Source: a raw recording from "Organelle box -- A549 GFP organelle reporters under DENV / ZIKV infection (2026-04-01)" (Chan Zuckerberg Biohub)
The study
Live A549 human lung adenocarcinoma cells, each well carrying one GFP-tagged organelle marker (SEC61B, TOMM20, EEA1 or CLTA), were imaged in 3D every 6 h on a spinning-disk confocal. Wells were uninfected or infected with dengue or Zika virus, two replicate wells each per marker.

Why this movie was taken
It is one of 18 dengue fields with the SEC61B marker (wells A3, A4), to set beside Zika and uninfected fields; nobody chose it for what it shows. This field is from well A4. Left: GFP-SEC61B, marking the endoplasmic reticulum, as a maximum projection that may not span the whole cell depth. Right: label-free phase reconstructed from brightfield, one plane. There are 4 frames, at 0, 6, 12 and 18 h after the first; filming began a few hours after virus was added, dose not given. 0.352 µm per pixel. No channel reports which cells are infected. Fluorescence is shown with gamma 0.7 and fixed contrast; the brightest parts can saturate. Bleaching, drift and focus are uncorrected, and cells can move, divide or detach unseen between frames.

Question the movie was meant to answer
Does the distribution or brightness of the ER marker, or the cells' appearance in phase, change over 18 h in a dengue-exposed well, and if so in which cells?

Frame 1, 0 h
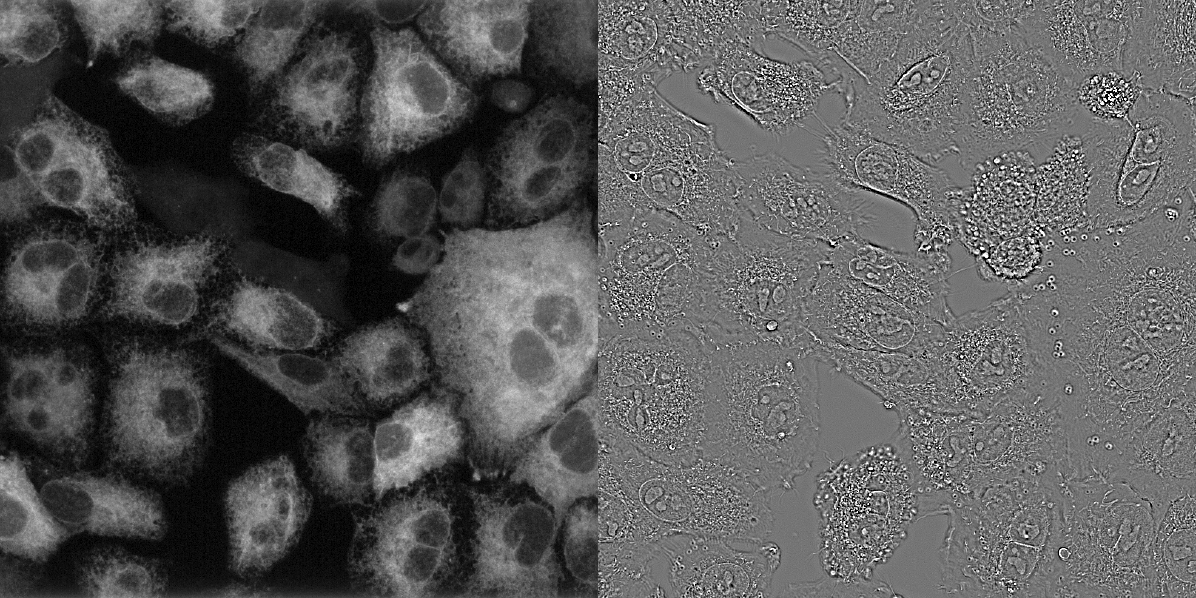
These A549 lung epithelial cells carry GFP on SEC61B, a tail-anchored subunit of the translocon through which new proteins enter the endoplasmic reticulum. The marker outlines the nuclear envelope, dense perinuclear ER and the peripheral network. Dengue depends on this organelle: in other work its polyprotein is made and inserted at ER membranes, its RNA is copied in vesicles invaginated into the ER lumen (PMC8041242), and virions assemble at the same membranes. The movie asks whether that use visibly remodels the ER or sickens cells over 18 h.

A few hours after virus addition, most cells are flat and attached, with ER dense around the nucleus and thinning into a lacy edge; nuclear rims are intact and I see no compact ER inclusion. SEC61B level already varies widely, from nearly dark cells to a huge, bright cell with two nuclei, probably from differences in expression, thickness and ploidy. A cluster of compact cells beside that giant is packed with granules or vesicles in phase and dim in SEC61B, yet keeps nuclear envelopes, so those cells may be stressed or only incompletely spread. Another granular cell, lower in the field, keeps a fairly bright ER. Uninfected wells also contain granular or blistered cells at this time, so neither feature identifies infection; these differences are the baseline for each cell.

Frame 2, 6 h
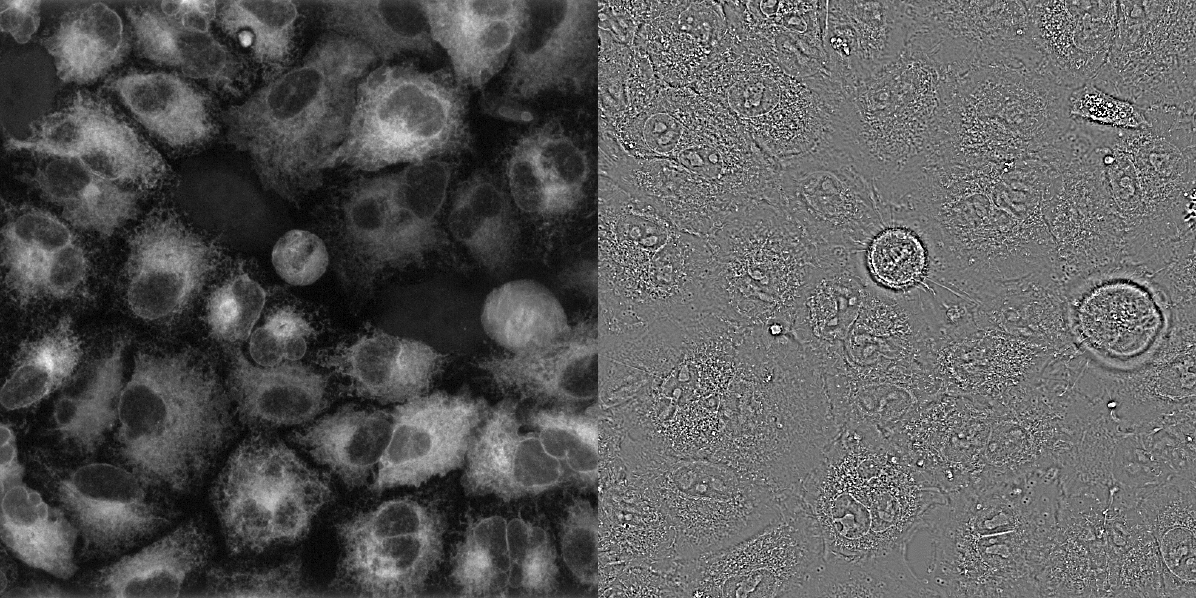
A few cells have begun to gather their ER beside the nucleus. The clearest are two small neighbours in mid-field, probably daughters of the one bright cell that lay there: each holds a dense, SEC61B-bright ER body with a small dim centre, and one nucleus is lobed around it. Several others, including a binucleate cell beside the former granular cluster, show only a diffuse concentration between or beside their nuclei. Milder, diffuse gathering also occurs in uninfected wells, so only the compact bodies suggest early viral remodelling, and recent division could contribute.

Most cells have stayed attached and spread into the gaps, while two have rounded up. The smaller is probably in metaphase: its ER surrounds a dark band where chromosomes would exclude membrane, and retraction fibres still tether it. The larger sits where the giant binucleate cell lay, and is probably that cell pulled in. Its ER is bright and streaky with no nuclear rims, which fits mitosis but also detachment or early death; rounding thickens the cell, so its brightness need not mean more ER.

Dim cells where the granular cluster lay are now flat, with clear nuclei and lacy ER, so its granular look did not lead to loss. The lower granular cell has flattened too, though its ER is patchier.

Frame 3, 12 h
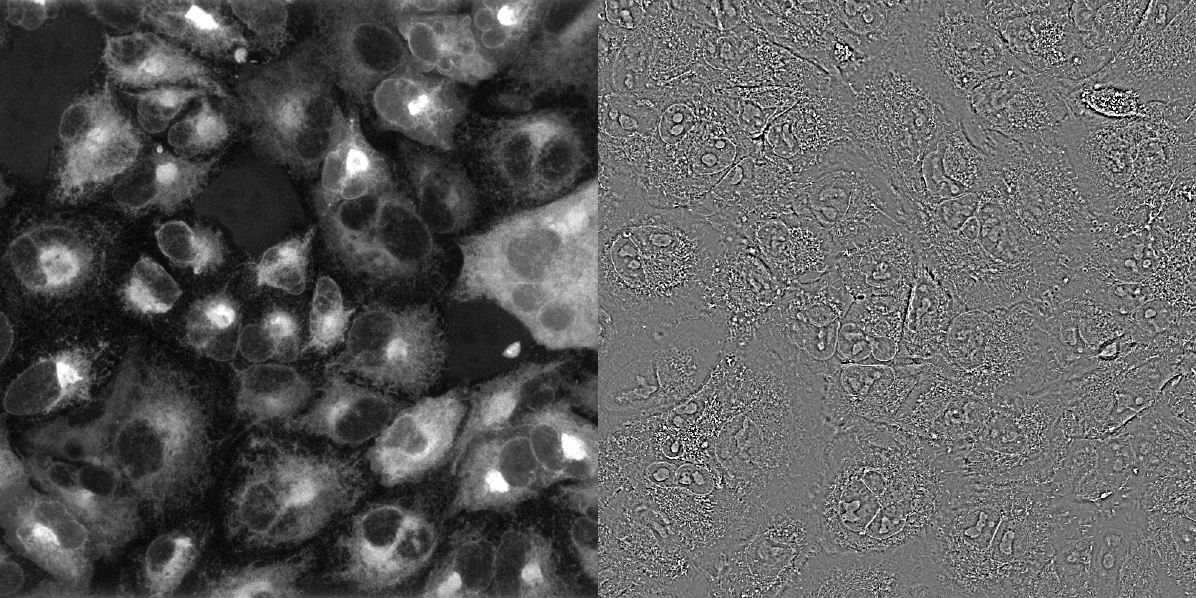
Many cells have now gathered ER membrane into a compact body beside the nucleus, the sharpest remodelling so far: the area of strongly concentrated SEC61B has risen about fivefold since 6 h. At least half the cells show a bright patch in the nuclear notch or between nuclei, some with a dimmer centre, while the nuclear rim and a fainter peripheral network persist. The small mid-field pair keep their bodies, so this is a lasting structure. Uninfected wells at the same time keep a lacy or diffusely juxtanuclear ER without such bodies, which argues against tagging or culture age alone. It fits dengue replication, which in other work builds convoluted membranes and vesicle packets from the ER (PMC8041242) and concentrates ER in perinuclear replication compartments (PMC10754076). A stress response to infection could add to it. The marker could be concentrating through redistribution, membrane growth or local thickening.

The response is uneven: the upper-right binucleate cell has only a soft wedge of ER between its nuclei. Phase shows cells still flat with clear nuclei, so remodelling precedes any widespread visible death.

A giant cell, probably the larger rounded one, has re-spread with three unequal nuclear profiles. That weakens my death reading and suggests mitosis without completed cytokinesis. The metaphase cell is no longer round; small neighbours may be its daughters.

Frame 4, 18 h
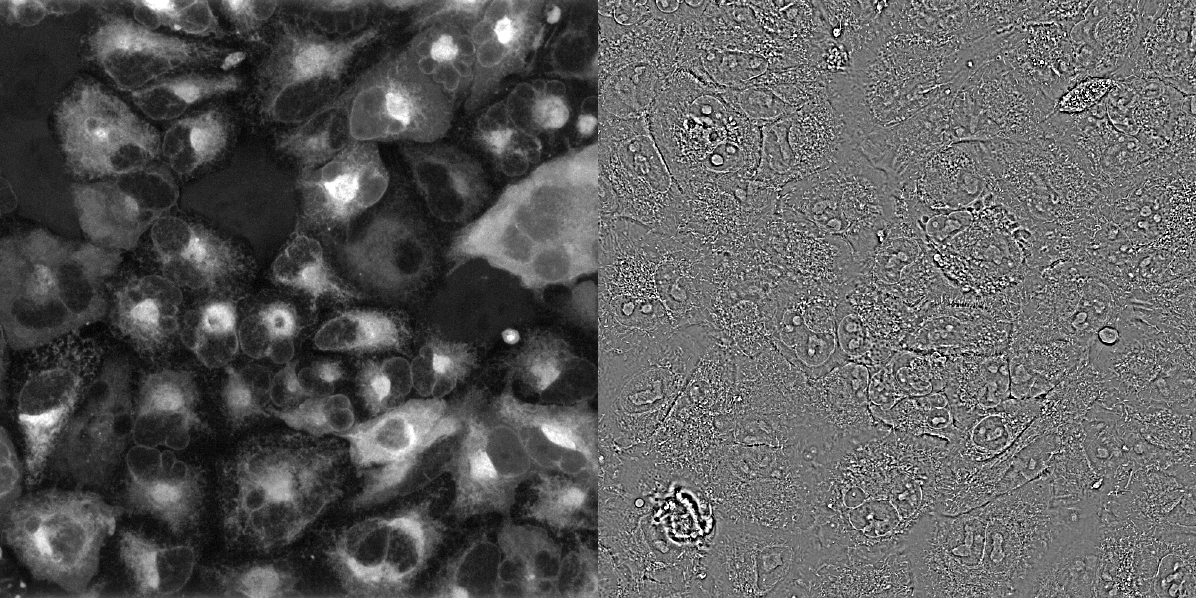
The cells have extended their ER remodelling more than intensified it: compact perinuclear bodies now appear in most marked cells, and nuclei bend or lobe around them, some into petals, while the total area of concentrated SEC61B grows only modestly. The two small mid-field neighbours still hold theirs, now clear rings with dark cores, perhaps membrane packed around a centrosome or Golgi region. In other work on A549 cells, West Nile and Zika replication membranes cluster at the microtubule-organizing centre inside a vimentin cage (PMC13288479); a similar dengue structure could indent nuclei. Mitotic errors could add to lobing, since notched nuclei also occur in uninfected wells. Near the upper-right binucleate cell's position, lobed nuclei now surround a SEC61B patch, though I cannot be sure it is the same cell.

The visible part of the giant cell still has a bright, diffuse ER around several nuclei, so the response remains uneven.

Phase suggests damage in a few cells. A blistered, refractile structure lies over a lower-left cell whose ER body persists; an upper-left cell has coarse vesicles between its nuclei, some excluding ER; and a dim mid-field cell is granular, with a scalloped edge and a smooth ER. Most stay attached. Uninfected wells still lack these bodies at this time, so culture age and tagging do not explain them. Infection is the likely cause, though no reporter shows it cell by cell.

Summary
SEC61B marks the ER, the membrane network where A549 cells make and insert proteins. In other work dengue copies its RNA in invaginations of this membrane (PMC8041242). At 0 h the ER was dense around the nucleus and lacy toward the edge, and its brightness varied widely between cells. At 6 h two small neighbours, probably sisters, already held compact ER bodies, and a few other cells held diffuse ER beside or between nuclei. Two cells had rounded: the smaller was probably in metaphase, the larger probably the giant binucleate cell. By 12 h at least half the cells had a compact, SEC61B-bright juxtanuclear body, with the nuclear rim and a fainter periphery retained. The giant had apparently re-spread with several nuclei. By 18 h most readable cells had such a body, often with lobed nuclei around it. The early granular cluster did not simply die, since flat cells occupied its place at 6 h. At 18 h only a few cells looked blistered, vacuolated or granular. Viral remodelling is the likely explanation, because uninfected wells show no such bodies, but no reporter proves it in any one cell.

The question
Yes for ER distribution. Strongly concentrated SEC61B covered about 70, 330, 1,630 and 1,890 µm² of this field at 0, 6, 12 and 18 h, so most of the change came between 6 and 12 h. The same measure reached about 920 to 1,340 µm² by 18 h in two further dengue fields, one from the other dengue well. It stayed below 150 µm² throughout one field from each of the two uninfected wells, where no compact bodies appeared. One Zika field showed a weaker rise in fewer cells. Culture age and tagging therefore do not explain the change; exposure to virus probably does, though whether directly through replication membranes or through a stress response is open. Field-average SEC61B rose only about a tenth, but saturation at 12 and 18 h and cell thickness prevent a claim about total marker. The change affects small and medium cells across the field; the visible part of the giant lacks a clear compact body, and nearly dark cells, also present uninfected, cannot be judged. Phase shows no widespread damage. Granular or blistered cells occur without virus too, so the few abnormal cells at 18 h are not evidence of infection by themselves. The movie cannot say which cells are infected.

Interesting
1. Some ER bodies have dim cores, lasting from 6 to 18 h in the mid-field pair, and many adjoining nuclei are lobed. Membrane may be packing around the centrosome and pressing on the nucleus. I am confident of the association, not of the mechanism: notched nuclei occur uninfected. Other work disagrees on transport: West Nile and Zika clustering in A549 needed microtubules (PMC13288479), whereas movement of Zika ER clusters did not (PMC10754076). Test with pericentrin, vimentin and dsRNA staining, plus nocodazole, in dengue.

2. The giant cell probably entered mitosis and returned without dividing, with bright but diffuse ER. Bright marker thus need not bring compaction, though part of this cell is out of view. Identity across 6 h gaps is uncertain, so confidence is moderate. Image every 10 minutes with a DNA dye, then stain for NS3 and relate ER bodies to ploidy and GFP level.

3. Bodies brighten while much of the peripheral ER stays dim and the field average hardly rises, so existing membrane may be gathered inward rather than newly made. This is a guess. Measure unsaturated, whole-volume GFP per cell, photoconvert peripheral SEC61B, and check membrane packing by correlative electron microscopy.

